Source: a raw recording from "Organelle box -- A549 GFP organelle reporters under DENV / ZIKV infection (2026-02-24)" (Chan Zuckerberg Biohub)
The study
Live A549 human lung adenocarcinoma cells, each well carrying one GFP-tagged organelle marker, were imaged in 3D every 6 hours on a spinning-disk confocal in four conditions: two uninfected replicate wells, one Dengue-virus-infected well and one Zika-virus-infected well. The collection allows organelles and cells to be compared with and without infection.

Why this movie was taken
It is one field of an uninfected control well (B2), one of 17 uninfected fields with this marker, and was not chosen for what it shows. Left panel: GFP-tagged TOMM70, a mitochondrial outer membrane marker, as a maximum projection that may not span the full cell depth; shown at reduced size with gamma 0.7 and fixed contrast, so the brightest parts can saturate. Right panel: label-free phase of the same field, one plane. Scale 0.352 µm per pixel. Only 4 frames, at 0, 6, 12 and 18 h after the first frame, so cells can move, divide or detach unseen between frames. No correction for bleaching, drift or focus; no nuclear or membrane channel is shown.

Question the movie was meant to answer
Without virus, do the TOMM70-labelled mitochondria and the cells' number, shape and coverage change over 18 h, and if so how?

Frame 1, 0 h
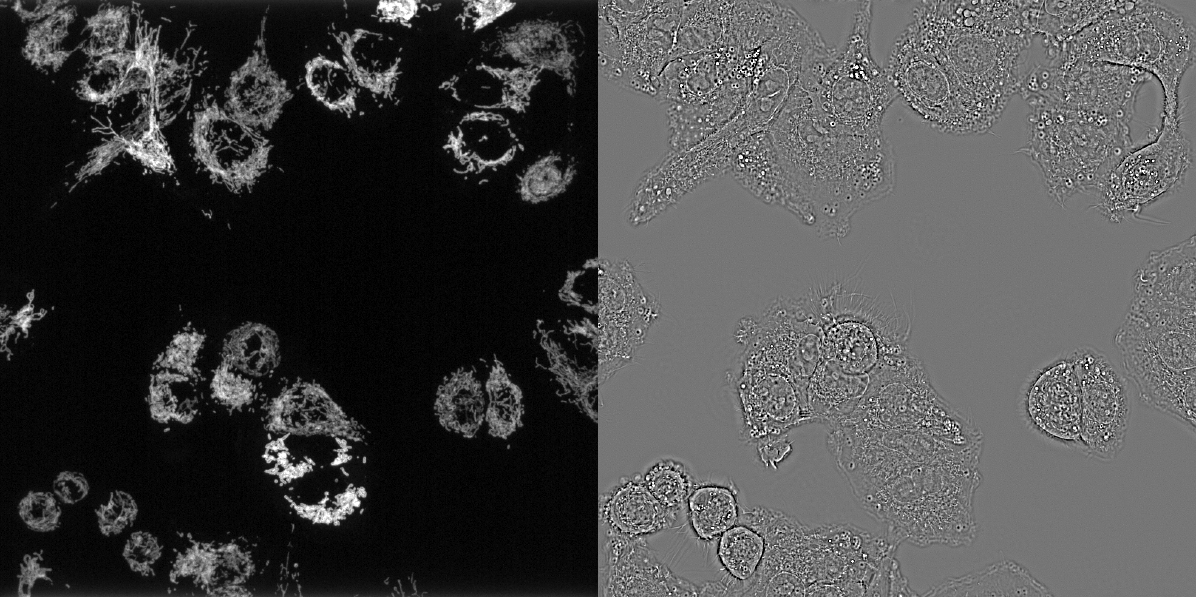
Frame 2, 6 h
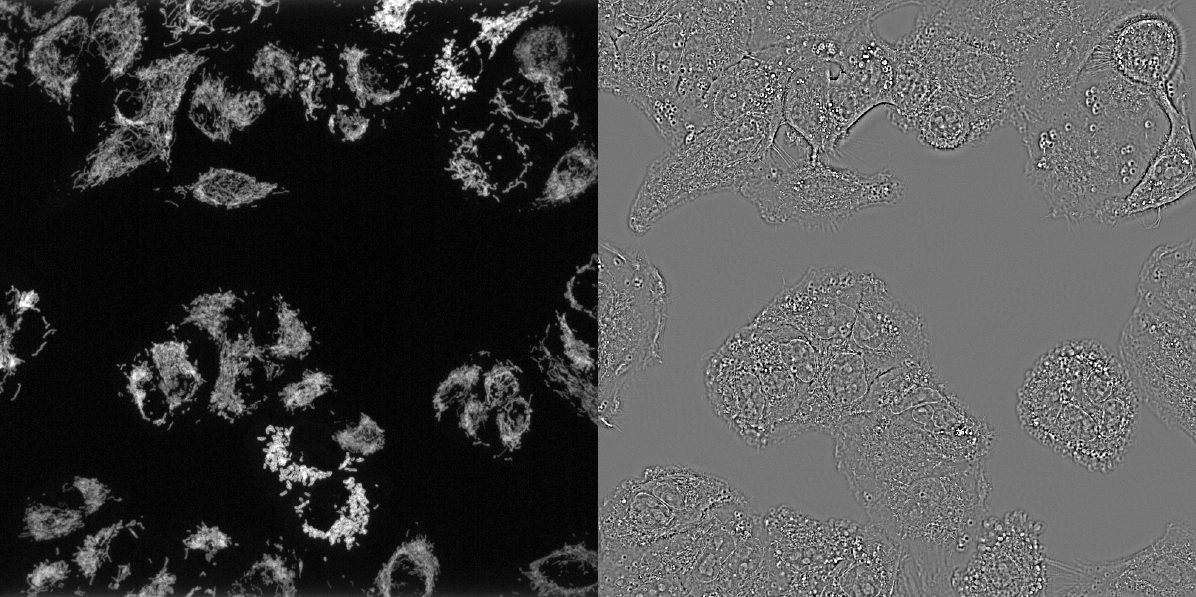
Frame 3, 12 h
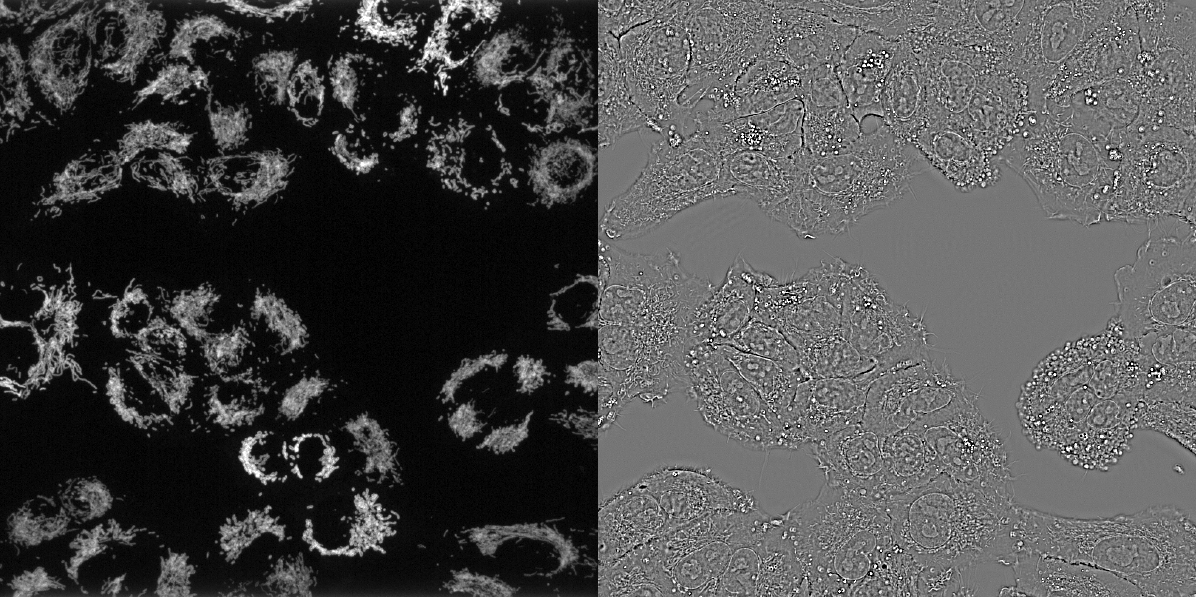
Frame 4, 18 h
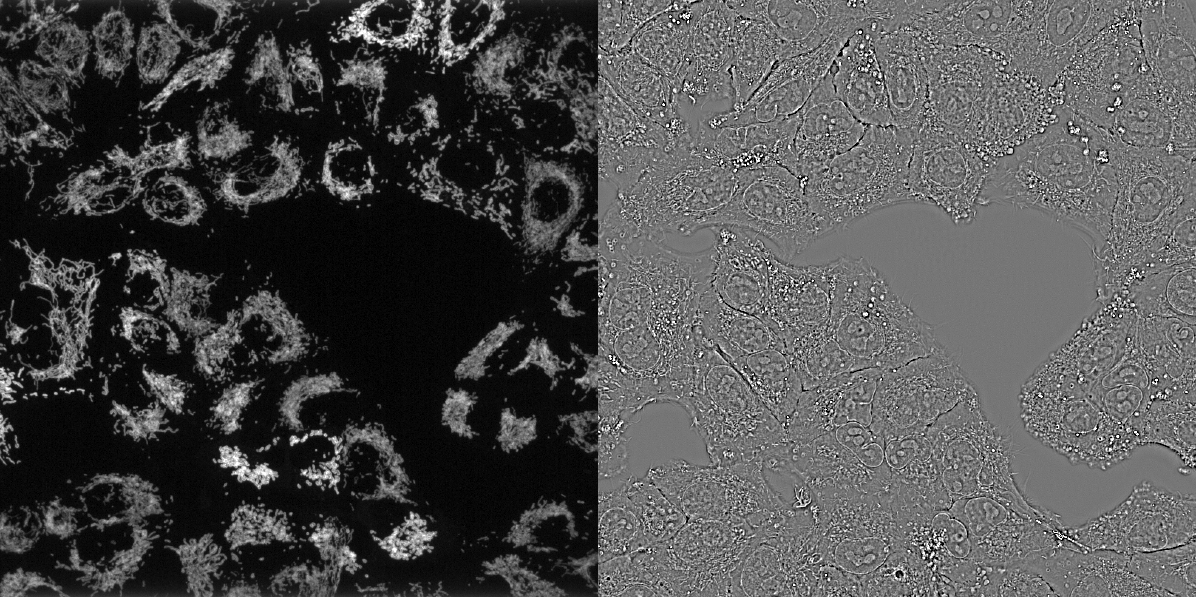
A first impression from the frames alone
Cells with the brightest TOMM70 are the ones with short, chunky mitochondria, and this state lasts 18 h. The brightest cells in every frame carry blunt, clumped or fragmented mitochondria, while dimmer neighbours in the same islands keep fine threads. The bright cells stay attached and spread, and the state appears to pass to probable daughters at 12 h. A dose effect of the tagged import receptor on outer-membrane shape or clustering is one inference. Stress or a pre-existing subclone is another. This would confound any infected-versus-uninfected comparison of fragmentation. Saturation can make threads look fatter, so the visible gaps between fragments are better evidence than apparent width.

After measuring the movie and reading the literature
Brightest TOMM70 cells are only sometimes chunky
Two of the brightest cells in this field keep short, blunt mitochondria and similar cells hold their place for 18 hours, but over four uninfected fields only 6 of the 20 brightest regions looked chunky and 8 of 20 had long threads, so brightness is a poor guide to mitochondrial shape.

The claim to test was that the cells brightest for TOMM70-GFP are the ones with short, chunky mitochondria, possibly because the tag harms them.

What fails first. At 0 h, over four uninfected fields, I took the five brightest well-spaced regions per field and five dimmer ones, equalised brightness and scored shape with intensity hidden. Chunky mitochondria appeared in 6 of 20 bright and 2 of 20 dim regions, not a significant difference, and 8 of the 20 bright regions had long threads. Automatic measures found the brightest regions more fragmented in the main movie only, in none of five others, and less fragmented in one dengue-well field. With crowding partialled out, end points ran against the claim in all six movies. Scores pooled over all frames do show a weak trend (rho 0.33; 0.24 without the featured lineage and saturated crops), with 9 of 18 top-bin crops chunky, but the same lineages recur over frames. I had seen the movies, and regions are not verified cells.

What is seen. The lower-island pair is the brightest at 0 h and has blunt, wide mitochondria. Bright chunky cells, apparently four though one only medium bright, occupy the same place at 12 and 18 h. Daughters are inferred; no division was filmed. Phase shows attached, spread cells. The main field also contains bright threaded cells and a dim fragmented one.

Could the data handling produce it? Clipping does not: few pixels saturate and simulated clipping lengthens objects. The maximum projection could contribute, because thick or stacked mitochondria look brighter at equal tag density; raw stacks are needed to tell. Six-hour gaps prevent lineage proof.

Two single-cell histories, both in virus wells with unknown infection status, separate brightness from shape: a bright cell turns from threads to pieces beside much dimmer chunky cells, and bright short-mitochondria cells are followed by a bright threaded pair.

My reading, about 65%, is that a few lineages combine high tag level with swollen, short mitochondria in a cell line already known to be patchy. PMC7993880, which I opened, describes swollen mitochondria in ordinary A549 cultures lasting at least four hours, without this tag. A dose or threshold effect is less likely, about 18%, but 20 against 20 regions cannot exclude a moderate one. Cause is untested: there is no untagged stain, sorted expresser control or raw stack. The record has no paper and gives no tagging method. What is left as new is one pair, so interest is low; matching reporter level between wells remains a sensible precaution.

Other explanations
Probabilities are of the main cause and sum, with the 65% above, to 100%.
1) Dose or threshold effect of the tagged receptor on the outer membrane, about 18%. For: pooled trend, top bin 9/18. Against: 8/20 brightest regions threaded at 0 h, 2/20 dim ones chunky, 0/5 other movies by automatic measures. Untested without an independent stain.
2) Purely geometric or projection effect (swollen or piled-up mitochondria look brighter at equal tag density), about 12% alone. For: expected for a membrane marker in a maximum projection. Against: bright thin threads exist, so tag level varies too. Not testable without raw stacks.
3) Stress or dying cells, about 3%. Against: pair attached and spread, place still occupied at 18 h. No stress marker.
4) Display saturation, about 2%: checks.

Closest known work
PMC7993880 (opened; passages) is the nearest: A549 cells in ordinary culture often hold swollen 'mito-bulbs' beside tubular mitochondria, 'markedly heterogeneous', stable over 4 h, commoner in DMEM and with time on the dish. Same: cell line, short/spherical forms, persistence. Differs: no TOMM70-GFP, no relation to tag level, 4 h not 18 h, no lineage. Left as new: only that one pair here combines the highest tag signal with chunky mitochondria and is succeeded in place by similar cells at 18 h.
Not opened, abstracts only: PMC2778554 (outer-membrane-anchored DMPK isoform fragments and clusters mitochondria; other protein, transient); PMC6397297 (Lifeact-TagGFP2 dose-dependent artefacts; other structure); PMC8301041 (Tom20 gradients within cells, not between cells); PMC4402611 (knock-in tagging against overexpression artefacts).
Eight searches found no cell-by-cell study of TOMM70-GFP level and shape.

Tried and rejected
Ridge width at half maximum: correlates with brightness in 5 of 6 movies (0.19-0.45; ZIKV_1 0.09, not significant) but does not separate the visible chunky pair (4.0-4.25 px) from threads (4.0-5.0), so not used. Distance-transform width correlates in most frames (not in main frame 4, rho 0.06) but rises under simulated gain (3.44 to 3.80). Isolated objects: brightest 7% of cells v lower 70% no width difference in any of 6 movies; length shorter only in DENV_4 (4.89 v 5.91, p=0.03); main movie width 3.26 v 3.06, p=0.26. Only separate fragments qualify, so this null is weak. End points and length index agree with hidden scores (rho 0.55, -0.55) but not all known cases, and depend on crowding; with density partialled out, length falls to -0.18 to 0.05 and end points become -0.12 to -0.38, i.e. against the claim. Watershed regions over-split cells: counts are of regions, not verified cells.

